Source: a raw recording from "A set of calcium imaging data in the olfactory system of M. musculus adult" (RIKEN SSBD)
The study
In vivo two-photon GCaMP imaging of the adult mouse olfactory system (sensory neuron cell bodies, their axon terminals in glomeruli, mitral/tufted cells), comparing activity during nasal airflow and during odors at several dilutions.

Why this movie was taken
It is one odor trial from that collection, a full-field recording in a living, tracheotomized mouse. GCaMP3 (brighter when calcium rises) is thought to label mitral/tufted cells, here their dendrites in glomeruli (inferred). Odor: octylamine 1:100 (dilution from the file name). Artificial sniffing, one cycle per 0.6 s (inferred). Stimulus times are not recorded; odor onset is inferred at about 55 s, its end is unknown. Both panels show the same 509 x 509 µm field (1.99 µm per pixel). Left: fluorescence in gray. Right: dF/F against the mean of 48-53 s, blurred: black no change, red +30%, yellow +80%, white +150% or more, blue -25%, cyan -50%. 88 frames, 0.429 s apart, 3-frame running mean, covering 39.9-77.3 s of an 81 s recording. No motion or bleaching correction; single sniffs are not resolved and flicker or banding may be aliasing.

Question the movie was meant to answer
Does fluorescence change around the time of the odor, and if so where, when, in which direction and for how long?

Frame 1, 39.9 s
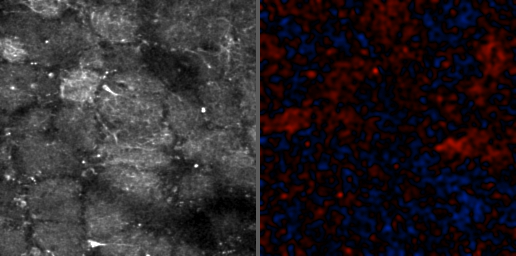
The tissue is the glomerular layer of the olfactory bulb in a living mouse. Each glomerulus is a ball of neuropil where axons of sensory neurons carrying the same odorant receptor release glutamate onto the apical tuft dendrites of mitral and tufted cells, while periglomerular and short-axon cells shape that drive through inhibition. GCaMP3, presumably in the mitral/tufted cells, makes the rounded patches of fine, tangled processes visible, separated by darker seams of unlabelled cells and, in the broad dark bands, probably blood vessels. A few brighter cell bodies with a tapering process may be tufted cells.

The experiment asks which glomeruli octylamine, an amine, will excite or suppress. Artificial sniffing probably drives air through the nose throughout, and in other work airflow alone, natural or by artificial sniffing, activates sensory axons in about half of all glomeruli (reviewed in PMC13116878), so the pre-odor state need not be silent.

About 15 s before the inferred odor onset, most dendrites sit near their later reference level. A few glomerulus-scale patches, clearest on the right side of the field, are about 7% higher on average and about 15% at their brightest points, with a weaker one near 4% at the left edge. Their calcium may be fluctuating spontaneously or with airflow; slow drift cannot yet be excluded.

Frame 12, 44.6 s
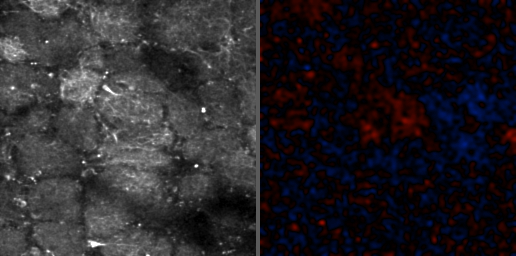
Before odor, the mitral/tufted dendrites show only weak, changing activity, with no sustained response. The patches raised at 39.9 s do not persist: the one toward the right of the field has largely gone by 40.8 s, the left-edge patch fades over about 2 s, and the upper-right one dims, returns at 41.6 s and dims again. A compact site at the right edge is the liveliest: it rises to about 11% at 41.6 s, falls to baseline by 42.9 s and rises again by 44.6 s. Such quick reversals make slow drift an unlikely main cause.

By 44.6 s the large central glomerulus is about 5% raised and the tissue beyond its right-hand seam about 3% lowered. The difference follows a glomerular border, as expected if the tuft dendrites within one glomerulus share input and are coupled, as other work shows (PMC12637039). Airflow-driven sensory input or spontaneous bursts could produce this, and inhibition could contribute to the dip, but sniff-locked signals aliased by the slow sampling could look similar. At about 10% or less when averaged over a site, these swings set the background an octylamine response must exceed.

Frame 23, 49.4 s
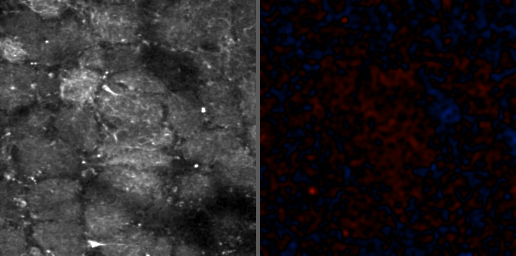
The mitral/tufted dendrites remain in their weak, shifting pre-odor state, and no glomerulus starts a strong response. The central glomerulus loses its raised signal within little more than 1 s, from about 5% at 45.1 s to about 1% by 46.3 s, a speed that indicator decay and the running mean could largely explain. What outlasts it is not a patch of its tuft but a small branched site with a tapering process in the seam beside it, probably one tufted cell or dendritic trunk: this stays about 8% raised until 46.3 s and fades by 47.2 s, so that cell probably fired a separate spontaneous or airflow-driven burst.

Across the seam, the neighbouring glomerulus stays about 3% low through most of the interval, while the tissue farther right rises by about 2% at 47.6 s and dips again by 48.5 s. These neighbours therefore do not move as one. The persistent dip may not be inhibition: later activity within the 48-53 s reference period could raise that glomerulus's baseline.

By 49.4 s a rise of only about 2% spans the central glomerulus and its surroundings. Because it crosses glomerular borders, shared airflow drive is as plausible as local activity.

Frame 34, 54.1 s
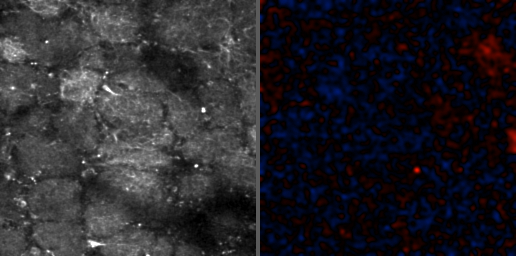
Two sites of mitral/tufted dendrites on the right of the field gain a little calcium near the end of this interval, while most glomeruli stay near baseline. A diffuse patch at the upper right reaches only about 6% and a compact one at the right edge about 10%, both by 53.7-54.1 s, with a faint patch at the top at 53.7 s. This precedes the inferred odor onset by more than the running mean should blur, and both right-hand sites flickered to similar levels between 40 and 46 s, so spontaneous or airflow-driven bursts are the likelier reading; persistence and further growth would favour odor.

The glomerulus across the central seam moves first and separately: about 3% low at 49.4 s, it rises by 51.1 s, fills a rounded outline at about 4% by 51.9 s and fades by 52.8 s. That burst lies within the reference period, strengthening the view that its earlier dip was partly a raised baseline. The broad rise at 49.4 s is gone by 50.2 s, so it was no sustained activation.

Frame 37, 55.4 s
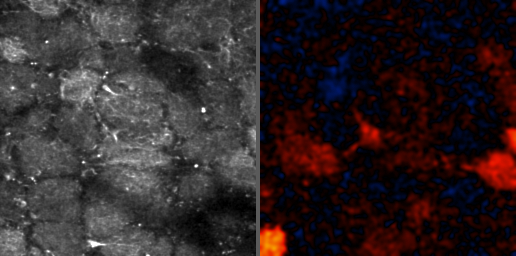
Mitral/tufted dendrites in several separate glomeruli take up calcium almost together, the pattern expected when octylamine reaches sensory neurons carrying different receptors. Nothing comparable is present at 54.9 s, yet by 55.4 s the lower-left corner glomerulus is up by roughly 50%, two patches at the right edge by about 25-30%, a glomerulus at the left by about 10%, and fainter sites at the bottom by less. The running mean probably dilutes the first odor-driven frame, so the underlying jump may be larger.

A compact site with tapering extensions, in the seam beside the central glomerulus, also brightens; it is probably a tufted cell or dendritic trunk recruited with its tuft.

The patches at 53.2-54.1 s weakened before this rise, so they now look more like spontaneous or airflow-driven activity than early odor. The brightly labelled glomerulus left of centre stays slightly low, but it was already low at 54.1 s, so odor-evoked inhibition is not shown.

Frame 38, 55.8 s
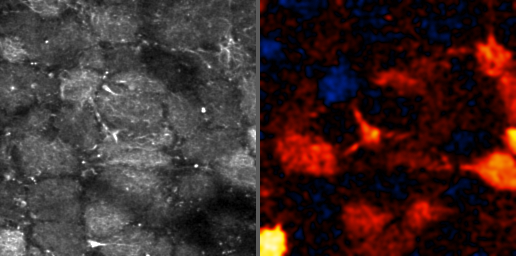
The octylamine response strengthens across the glomeruli that had just begun to respond. The lower-left corner glomerulus doubles from about 50% to 110%, just what the running mean would make of one sudden jump, so its dendrites may already be fully driven. The right-edge sites reach about 45-70%, while the left glomerulus gains less, near 25%. This ranking fits receptors that differ in affinity for octylamine, but baseline brightness and GCaMP3 expression also affect dF/F.

Weaker sites now stand out too: tangled processes at the upper right, two glomeruli near the bottom, and the upper rim of the central glomerulus, whose interior stays near baseline. The seam-side cell brightens along its tapering processes, supporting a single activated tufted cell.

The brightly labelled glomerulus left of centre now dips more evenly across its rounded outline, to about -8%. Inhibition by local interneurons could lower it, but so could a loss of tonic or airflow-driven sensory input, and nothing here separates the two.

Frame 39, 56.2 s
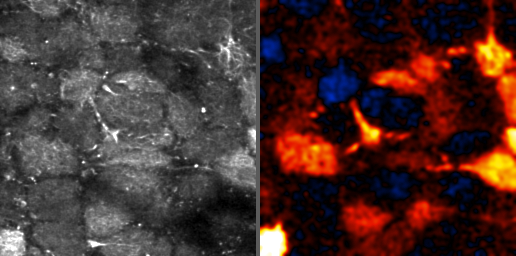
The octylamine response now separates into sites that are already complete and sites that are still recruiting mitral/tufted dendrites. The bottom pair of glomeruli has barely changed. The lower-left corner glomerulus reaches about 150%, but its climb in large steps since 54.9 s is what the running mean makes of one sudden jump, so its drive need not still be growing.

The tangled dendrites at the upper right lag behind, their brightest parts rising from about 45% to 85%, and a process leading away from them and beaded segments nearby brighten too. This suggests that calcium enters along the dendrites of activated cells, probably through voltage-gated channels as spikes spread, as well as at synapses in the tuft.

The central glomerulus's upper rim climbs to about 40-50%, joined by a new patch beside it near 35%, while its interior slips slightly below baseline. The rim I assigned to this glomerulus may therefore belong to a separate, odor-driven one. Lateral inhibition or reduced sensory drive could explain the interior dip, as in the still-lowered glomerulus left of centre, but one frame at about -3% matches pre-odor fluctuations.

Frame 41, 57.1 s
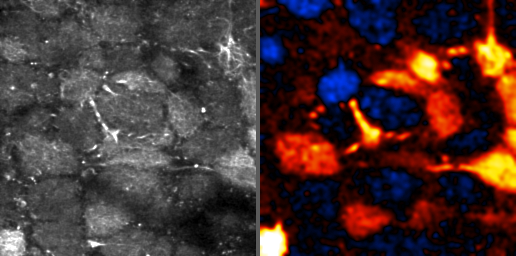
The octylamine response is now spreading to later glomeruli while the first responders level off. Just beyond the central glomerulus's rim, a small glomerulus climbs from about 35% to nearly 100%, and the glomerulus across the central seam fills from about 15% to 30% within a rounded outline. These rises outlast the blur of a common 55.4 s onset, so recruitment is staggered. Lower-affinity receptors, odor building up over sniffs, or slow release from inhibition could explain it. By contrast, the left glomerulus stops rising, the right member of the bottom pair weakens, and the compact site at the right edge already falls from about 100% to 70%, perhaps through adaptation or feedback inhibition.

Suppression also strengthens: the glomerulus left of centre deepens to nearly -20%, the central interior reaches about -6%, and rounded patches at the top dip evenly. Sharp borders beside excited neighbours argue against a uniform focus shift. Interneuron inhibition is one cause, but in other work suppressed mitral/tufted calcium was nearly always matched by reduced glutamate release onto the same tufts (PMC8059884), so lost sensory drive is at least as likely.

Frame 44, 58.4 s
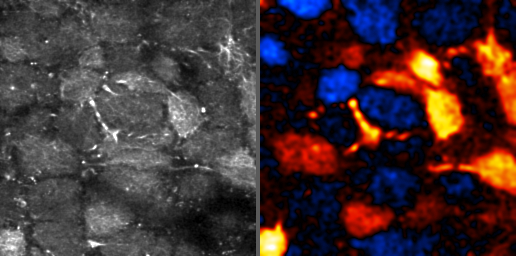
The octylamine response is now changing hands: late glomeruli keep recruiting mitral/tufted dendrites while several early ones lose calcium. The glomerulus across the central seam climbs steadily from about 30% to 75%, its tangled processes brightening throughout. A smaller glomerulus above the suppressed one left of centre emerges between 57.5 and 58.0 s and reaches about 20%, more than 2 s after the first responders, too late for the running mean to explain.

Meanwhile the lower-left corner glomerulus falls from about 145% to 110%, and the upper-right tangle, right-edge sites and left glomerulus also weaken; the compact right-edge site collapses to below 20%. Receptor adaptation, presynaptic inhibition of sensory terminals or interneuron feedback could cause this. The odor ending is a weaker explanation while other glomeruli still rise, unless those rises reflect release from inhibition.

Suppression becomes more uniform in the central interior, deepens to about -15 to -25% in the top patches, and appears along the bottom edge, which had briefly risen. Sharp glomerular borders and opposite changes side by side argue against bleaching or a uniform focus shift.

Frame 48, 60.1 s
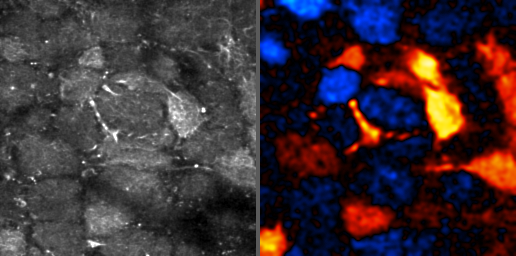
The octylamine response is narrowing toward late-recruited sites as most early glomeruli keep losing calcium. The small glomerulus above the suppressed one still climbs, from about 20% to 37%, along with a tapered extension hugging its neighbour's border, and the glomerulus across the central seam levels off just above 80%. Meanwhile the lower-left corner glomerulus halves to about 55%, the left one falls by half to about 11%, and the right-edge and upper-right sites weaken. This decline over seconds is slower than GCaMP3 decay usually is, so their dendrites are probably still driven, but less with each sniff. Not all early responders fade: the left bottom glomerulus stays steady near 27%, which argues against odor simply ending.

The seam-side cell also stays bright along its processes, dimming only slightly, so its firing probably persists, though a thick trunk or soma may clear calcium more slowly than fine tufts.

Suppression holds left of centre and inside the central glomerulus, and from 59.2 s faintly includes the tissue just below it. That tissue was weakly raised around 57 s, so fading excitation that had masked a lowering is a simple explanation; spreading inhibition is another.

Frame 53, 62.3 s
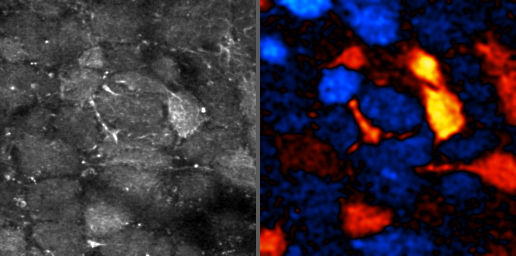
The octylamine response continues to decline, but unevenly, so mitral/tufted dendrites are probably losing drive glomerulus by glomerulus. The lower-left corner glomerulus falls to about 25-30% and the left one nearly reaches baseline, while the right-edge sites weaken. The seam-side cell dims along with its processes to little more than half its level at 60.1 s, suggesting less firing. By contrast, the small glomerulus above the one across the central seam stays near 80%, its larger neighbour slips only to about 70%, and the left bottom glomerulus holds near 27%. Persistent receptor input or weaker feedback inhibition could sustain these.

The small glomerulus above the suppressed one stops climbing and drops to about 26%, so late onset does not predict persistence.

Weak lowering spreads gradually into the tissue beside and below the persistent glomerulus and across a growing share of the field. Inhibition, lost tonic drive or fading excitation fits, and slight bleaching may contribute, but the image shows no loss of position or sharpness. The deeper, sharply bordered dips left of centre and at the top remain better evidence of local suppression.

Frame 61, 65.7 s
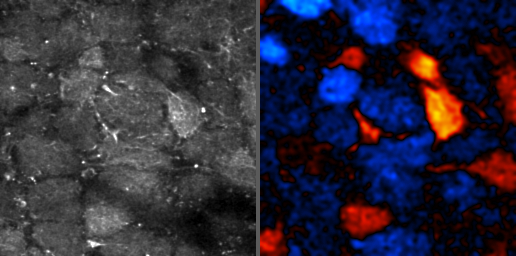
The octylamine response is now fading even in its most persistent glomeruli, so their mitral/tufted dendrites are probably losing drive too. The glomerulus across the central seam slips smoothly from about 70% to 53% and its small upper neighbour from about 80% to 54%, with no sudden drop to mark odor offset. Receptor adaptation, feedback inhibition or slow odor clearance could each produce this. The larger one dims more along the side away from the seam, perhaps because its tufts differ in drive.

The upper-right tangle and left glomerulus come within 5% of baseline, and the lower-left corner falls to about 19%. The left bottom glomerulus declines little, to about 22%, and the seam-side cell stays raised mainly at its branch point while its thin processes fade.

Suppression left of centre and at the top barely changes as excitation wanes, near -24% and -20 to -33%. This weakens a simple link to the strength of neighbouring excitation; lasting loss of tonic sensory drive or long-lasting inhibition fits better.

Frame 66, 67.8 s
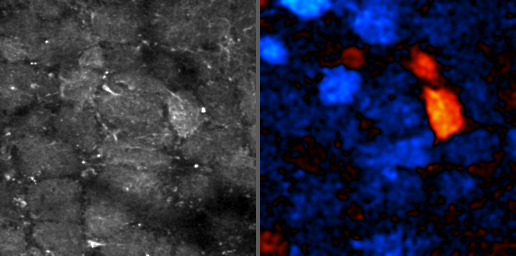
The octylamine drive now seems to stop abruptly for some mitral/tufted dendrites, perhaps because odor delivery ended near 67 s. The left bottom glomerulus and lower right-edge site hold near 15-25% until about 66.6-67.0 s, then collapse almost together to baseline by 67.8 s. The seam-side cell falls with them, even at its branch point, which weakens slow calcium clearance in a thick trunk as the reason it stayed bright; continued firing fits better. The running mean would spread even a sudden stop over about this time, and unchanged sharpness and position of neighbouring cells argue against a focus shift.

The glomerulus across the central seam only slips to about 46%. Its small upper neighbour holds above 40% until 67.4 s, then begins to drop, to about 28% by 67.8 s. If odor has ended, residual odorant acting on sensitive receptors, or prolonged network firing, could sustain the larger one. Suppression left of centre and at the top is unchanged, so it does not simply track the excitation that collapsed.

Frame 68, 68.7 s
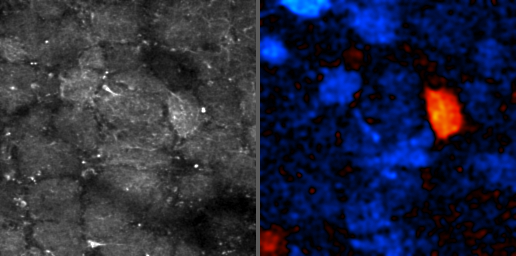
The mitral/tufted dendrites keep losing octylamine drive, now most clearly in a site that began to fall slightly later. The small glomerulus above the persistent one drops from about 28% at 67.8 s to 14% at 68.3 s and to baseline at 68.7 s, its half-fall about 0.3-0.5 s after that of the first sites. Residual odorant or network firing therefore sustained it only briefly. Its larger neighbour barely slips, staying near 43%, so their parallel decline earlier did not mean a shared drive. Higher receptor affinity, or firing maintained within that glomerulus, could explain the difference.

Sites that collapsed first now go below baseline: the left bottom glomerulus, lower right-edge site and upper-right tangle to about -11 to -13%, and the seam-side cell to about -9%, its process appearing as a thin lowered line. So many separate sites crossing zero together suggests lost tonic drive, feedback inhibition or after-hyperpolarization following strong firing rather than local drift. The glomerulus left of centre eases from -25% to -19%, probably the start of recovery, while the top patches and the lower-left corner glomerulus, near 13%, change little.

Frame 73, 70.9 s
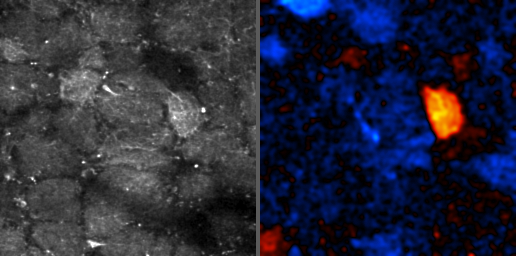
The bulb is now releasing some mitral/tufted dendrites from suppression. The glomerulus left of centre climbs from about -19% at 68.7 s to -8% by 70.9 s, the left bottom glomerulus recovers most of its undershoot, and the lowered tissue below the central glomerulus also weakens. Recovery soon after the excitatory collapse supports an odor end near 67 s, with either interneuron inhibition wearing off or airflow-driven input returning. The top-edge patch stays deeply lowered near -30%, so its suppression is longer-lasting or differently caused.

The glomerulus across the central seam rises again, from about 43% to 57%, peaking at both 69.6 and 70.9 s. Simple calcium clearance cannot explain a rise, so it is still driven, but part of this flicker may be sniff-locked signal aliased by the slow scan. Just beside it, two weak new rises begin: a compact patch above it reaches about 8%, and the tissue below it climbs just past baseline.

The seam-side cell's process sinks further, toward -25% at its lowest spot, and stays there for several frames, as the lower right-edge site does near -15%. These undershoots are therefore no single-frame fluctuations. Deepening this late suggests reduced tonic firing or inhibition more than brief after-hyperpolarization.

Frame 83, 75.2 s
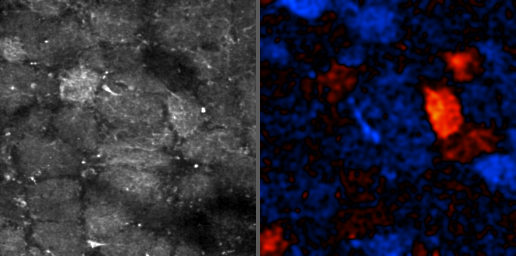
The bulb is shifting from odor response to after-effects: the persistent glomerulus loses more of its drive while some formerly suppressed mitral/tufted dendrites rise above baseline. The glomerulus across the central seam fades, with small flickers, from about 57% to 33%, so residual odor or network firing is probably waning.

The glomerulus left of centre, still at about -8% at 70.9 s, overshoots from 73.0 s and then holds near 6%. Tissue just below the persistent glomerulus, lowered during odor, reaches about 13% between 73.4 and 74.7 s, then eases. Rebound firing after inhibition or returning airflow drive could explain both; they are barely larger than pre-odor swings but more sustained. A compact patch just above the persistent glomerulus climbs steadily to about 20%, so late activity is not confined to clearly suppressed sites.

One late odor responder moves the other way: the small glomerulus above the one left of centre loses its last excitation and falls to about -8%. The top-edge patch recovers only partly, to about -20%, and the right-edge dip and seam-side process stay low. This uneven recovery favours local causes over a field-wide drift.

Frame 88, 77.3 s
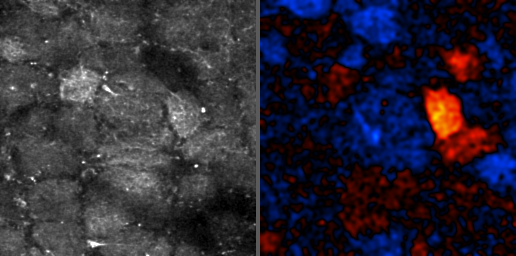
The persistent glomerulus across the central seam is still active about 10 s after the inferred odor end: it holds near 33-37% until 76.4 s, then climbs to about 47%. Residual octylamine or coupled tufts re-exciting one another could keep it firing. Its short dips and rises need not be bursts of firing, because a 0.6 s sniff sampled every 0.43 s would produce a slow false rhythm of about 1.5 s.

The glomerulus just below it weakens to about 3% at 76.0 s, then rises to roughly 17%, a second swing like that near 74 s. Neighbours sharing this late rise could receive common airflow drive or disinhibition, although aliased sniff signals may contribute. The glomerulus left of centre stays about 7% above baseline and the compact patch above the persistent glomerulus near 22%, so these after-effects are sustained. Tissue below the central glomerulus also rises weakly and broadly, within the pre-odor range.

Meanwhile the lower-left corner glomerulus, the strongest early responder, falls from about 16% to 8%, and the small glomerulus above the one left of centre sinks to about -12%. The top patches, right-edge site and seam-side process also remain low at the movie's end, so the bulb has not fully returned to its pre-odor state.

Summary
In each glomerulus, sensory axons carrying the same receptor excite mitral/tufted dendrites, while local interneurons restrain them. Before odor (39.9-54.1 s), the presumed mitral/tufted dendrites showed only weak, changing activity, about 10% or less averaged over a site. At 55.4 s several separate glomeruli gained calcium almost together; the lower-left corner one jumped to about 150%, as fast as the running mean can show. Others joined later (56-60 s), including the one across the central seam, which reached just above 80%. Meanwhile the bright glomerulus left of centre, the central interior and patches at the top fell below baseline. Early responders declined from about 57-58 s, probably through adaptation or inhibition. Several remaining sites collapsed at 66.6-68.7 s, perhaps at odor end, and some went below baseline. The glomerulus left of centre recovered by about 72 s and slightly overshot. The glomerulus across the seam declined with small flickers and was still near 47% at 77.3 s, while some sites stayed low.

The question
Yes for the change itself, only partly for its cause. Nothing comparable is present at 54.9 s, but separate glomeruli rise at 55.4 s, and by 58.4 s excited and lowered glomeruli lie side by side with sharp borders. Two other octylamine trials of the same field repeat the sites, directions and order, with onsets and the collapse near 67.5 s agreeing within about 0.3 s at most sites, whereas pre-odor fluctuations do not repeat consistently. The tissue moves by less than half a micrometre. Chance, bleaching or a focus shift therefore cannot explain the main pattern. Rises last from about 2 s to 12 s in most sites, but more than 20 s in one. Lowering lasts about 15 s left of centre and more than 20 s at the top. Unrecorded stimulus times and no blank-air trial still leave the link to octylamine, exact latencies and cause of lowering unproven.

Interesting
1. One glomerulus far outlasts its neighbours, in all three trials. High-affinity receptors holding residual octylamine, or tufts re-exciting one another, could sustain it. I am confident of the persistence, not the cause; its roughly 1.5 s flicker is probably sniffing aliased by the scan. Faster imaging of sensory terminals there, with a recorded odor valve and several dilutions, would separate these.

2. Some excited sites later fall below baseline: the seam-side cell, the right-edge site and, by 77.3 s, the small glomerulus above the one left of centre. Because this repeats across trials, I am confident it is not random drift. Feedback inhibition or reduced tonic firing could cause it. Blank controls and local GABA receptor block would test it.

3. Suppressed glomeruli recover at different rates, and suppression left of centre barely weakened as neighbouring excitation waned. Separate inhibitory circuits could explain this, but so could lost sensory drive: in other work suppressed mitral/tufted calcium nearly always came with reduced glutamate input (PMC8059884). I am confident of the difference but unsure of its cause. Imaging glutamate and calcium together in these glomeruli, and stopping airflow without odor, would help distinguish them.

